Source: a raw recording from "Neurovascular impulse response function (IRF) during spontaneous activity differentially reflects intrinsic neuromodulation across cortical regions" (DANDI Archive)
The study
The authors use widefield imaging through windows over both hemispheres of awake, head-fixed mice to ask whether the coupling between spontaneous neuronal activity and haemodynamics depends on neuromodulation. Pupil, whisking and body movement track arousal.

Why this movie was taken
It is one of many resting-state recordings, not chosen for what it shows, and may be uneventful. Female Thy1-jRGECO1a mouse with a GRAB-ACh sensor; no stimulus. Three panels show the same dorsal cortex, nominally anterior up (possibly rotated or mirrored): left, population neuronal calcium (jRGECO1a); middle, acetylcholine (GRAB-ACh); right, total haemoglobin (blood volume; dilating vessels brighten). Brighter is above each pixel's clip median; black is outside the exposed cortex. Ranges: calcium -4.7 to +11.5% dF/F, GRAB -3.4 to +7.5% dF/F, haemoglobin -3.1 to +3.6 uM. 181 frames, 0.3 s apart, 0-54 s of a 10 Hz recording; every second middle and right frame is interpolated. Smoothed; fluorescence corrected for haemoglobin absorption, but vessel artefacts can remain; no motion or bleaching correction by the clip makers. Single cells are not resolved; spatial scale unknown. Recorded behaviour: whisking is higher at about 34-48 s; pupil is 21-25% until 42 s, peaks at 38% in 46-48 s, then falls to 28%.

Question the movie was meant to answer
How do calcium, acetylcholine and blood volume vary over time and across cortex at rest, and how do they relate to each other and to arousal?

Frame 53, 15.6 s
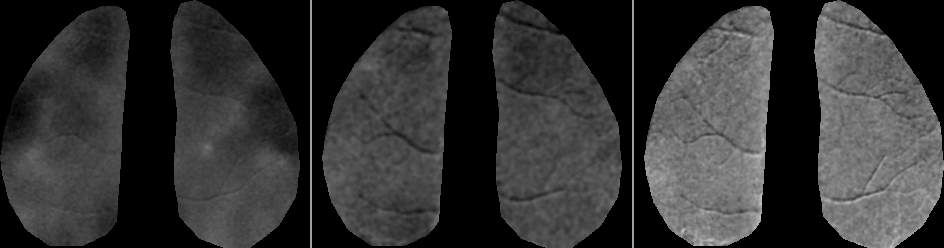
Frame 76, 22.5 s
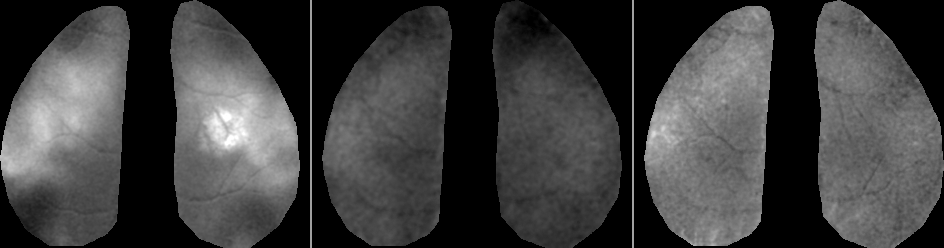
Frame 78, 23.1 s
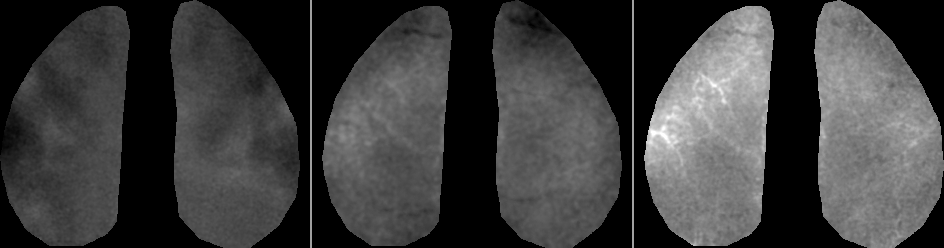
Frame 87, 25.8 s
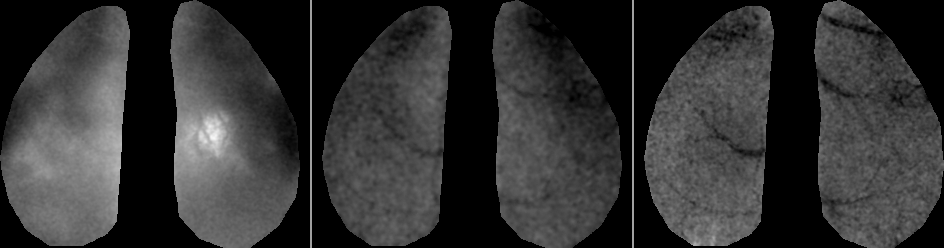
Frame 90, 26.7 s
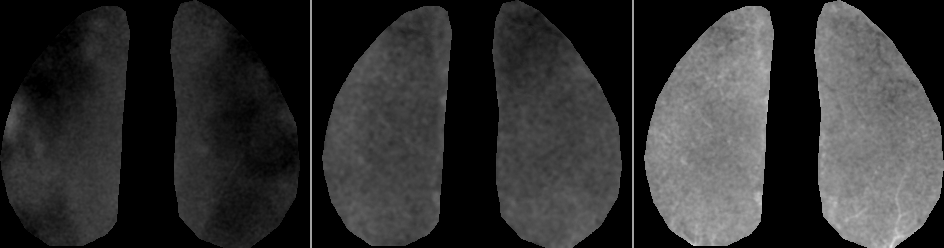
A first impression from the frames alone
At rest, a weaker left lateral activation gains a local arteriolar response that the intense right core burst lacks. Seen: left lateral calcium peaks around 21.6 s and fine branches over the same left lateral and central cortex fill strongly at 23.1 s. The right core fires intensely at 22.5 s with no matching blood focus by 23.1 or 24.6 s. This qualifies the summary's suggestion that a visible local response may need movement or arousal. Inference: coupling gain may differ by region, by duration (the left patch stays active for longer) or by the excitatory and inhibitory cells recruited. A global vascular swing may also unmask or hide local changes.

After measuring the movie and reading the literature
Longer local brain activity drew more blood
In one event in a mostly still mouse, a patch of left cortex active for about one and a half seconds was followed by a strong local rise in blood volume, while a brief flash on the right was followed only by the brain-wide rise, roughly as expected if blood volume follows the total amount of activity.

Against the reading first: in the only other recording of this mouse, summed calcium did not predict local blood volume (r about 0), and summed calcium clearly outdid peak calcium in only two of six movies. The claim is therefore kept to one event.

The contrast is in the pixels, but half its description needs changing. A left lateral patch of cortex is active from about 21 s, peaks at 21.6 s and is still active at 22.5 s. Vessels over the same part of the left hemisphere then fill, peaking at 23.4-24.0 s. Its rise above the global signal is 2.0 uM, about ten times quiet-time scatter. The right core flashes at 22.5-22.8 s and shows 0.13 uM, within scatter, although it rises with the rest of its hemisphere. The left activation was not weaker: its mean peak is 8.7% against 7.1-7.4%, and its integral nearly double. Pupil and whisking were quiet, but body movement was above median at 22-24 s.

Blood vessels respond over one to three seconds, so total activity should matter more than its brightest instant (PMC10592480). In this movie it does: a kernel fitted without the event predicts where blood rises (spatial r 0.71; at most 0.43 from other times), and 37 other quiet activations in 10 time clusters follow local integral (r 0.68), not peak. Tracking of the integral is present in five of six movies. The right core has local rises after longer bursts, once here during arousal and once in the other recording.

Some of the contrast is left over. The left patch exceeds prediction and the right core falls short. Left and right cores with similar integrals differ about eightfold. Conducted dilation, a known process (PMC7481125), could explain the lateral-to-medial spread, but calcium has the same order. Lower apparent gain in the right core is also possible, and could be optical; quiet-only kernels do not show it against left core. Higher gain in lateral cortex is unresolved: one method and the second recording of this mouse favour it, the other method does not once this event is removed.

Excerpting matters. Calcium is sampled every 0.3 s, so a short right burst may be mis-measured, and one 54 s clip holds one such event. Causation, vessel type and cell type are untested. The source paper was not found; its record addresses regional impulse responses in general. I judge this mainly ordinary, duration-weighted neurovascular coupling, at moderate confidence.

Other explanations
1. Low apparent gain in this animal's right core (contributes, about 45%). FOR: right 0.25 (CI 0.24-0.37), left core 0.43 (0.37-0.55); rec_16137740: 0.235 and 0.417, intervals overlapping. The sharp-edged right patch could have inflated dF/F through window, depth or expression (untested). AGAINST: with the quiet-only kernels of a check, right core (0.203) is not below left core (0.183); two recordings from other mice (rec_16137757, rec_16137880) show the reverse.

2. Conducted dilation from the left lateral patch along a shared arterial tree (contributes, about 40%). FOR: HbT half-rise runs lateral 22.42, frontal 22.88, core 22.95, medial 23.09 s; medial rises 1.9 uM with calcium of 1.1% at 22.5 s. AGAINST: that order also follows calcium, and sampling is 0.6 s. Vessel type is unknown.

3. Lateral cortex has higher coupling gain than the right core (about 20%). FOR: rec_16137740 gives right lateral 0.709 (0.42-1.11) and left lateral 0.318 (0.27-0.39) against right core 0.235 (-0.04-0.29); in a check quiet kernels give left lateral 0.263, right core 0.203. AGAINST: in a check, left lateral without this event is 0.157 against 0.25. The two methods disagree, so this is unresolved rather than refuted. No consistent lateral advantage in the other 4 movies.

4. Different excitatory or inhibitory cells recruited: untestable here.

5. Global HbT swing hides a right focus (partial, about 20%): subtraction leaves 0.1-0.4 uM.

6. Motion or absorption artefact makes the left branches (below 5%): lag, place and size argue against. Undersampled calcium as part of the contrast: about 25%.

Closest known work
NEAREST, opened: PMC10592480 (passages): Thy1-jRGECO1a widefield with HbT in awake mice. Neural events are followed by HbT in almost all regions; coupling is described as convolution with a gamma-shaped response. Same: indicator, rest, temporal integration. Differs: no single-event left/right comparison, and regional consistency of the HRF was not comprehensively evaluated. Left as new: only one unexplained left/right mismatch.

Also opened, passages only:
PMC11792086: resting coupling differs over mouse cortical regions; GCaMP event averages, no duration matching.
PMC4922613: local and large global haemodynamic components, the global one linked to pupil; visual stimulation, no calcium.
PMC7758068: HbT rises more with longer whisking; behaviour-driven.
PMC7481125: retrograde HbT propagation along pial arteries in awake mice, about 1.6 mm/s; whisker-evoked.
PMC11177117: jRGECO1a and GRAB-ACh imaging system; link to this dataset is inferred.
PMC11785022: brief and sustained vascular responses depend differently on type-I nNOS neurons.

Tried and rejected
Raw lagged correlation was dominated by shared signal and the arousal burst, so global-removed signals were used. An earlier block analysis in 12 px tiles gave mixed peak-versus-integral results; repeating the coarse-block test in all 6 movies with time-clustered bootstrap shows integral tracking in 5 and a failure in rec_16137740, so no general rule is claimed. With raw rather than local peak, rec_16137740 (0.32) and rec_16137753 (0.43, against local integral 0.40) favour peak if anything. The window search in a check had one better-ranked window near frame 30 or equal neighbours only in part: the printed ranking puts windows at frames 72-78 and 30 in the top eight, so the event map is not uniquely tied to its own calcium by that search; a check is the cleaner test. Right-core integral depends on method: 0.6-0.8 by regression, 3.1-3.5 by subtraction. Regional gains in other mice used the same pixel discs without atlas alignment.

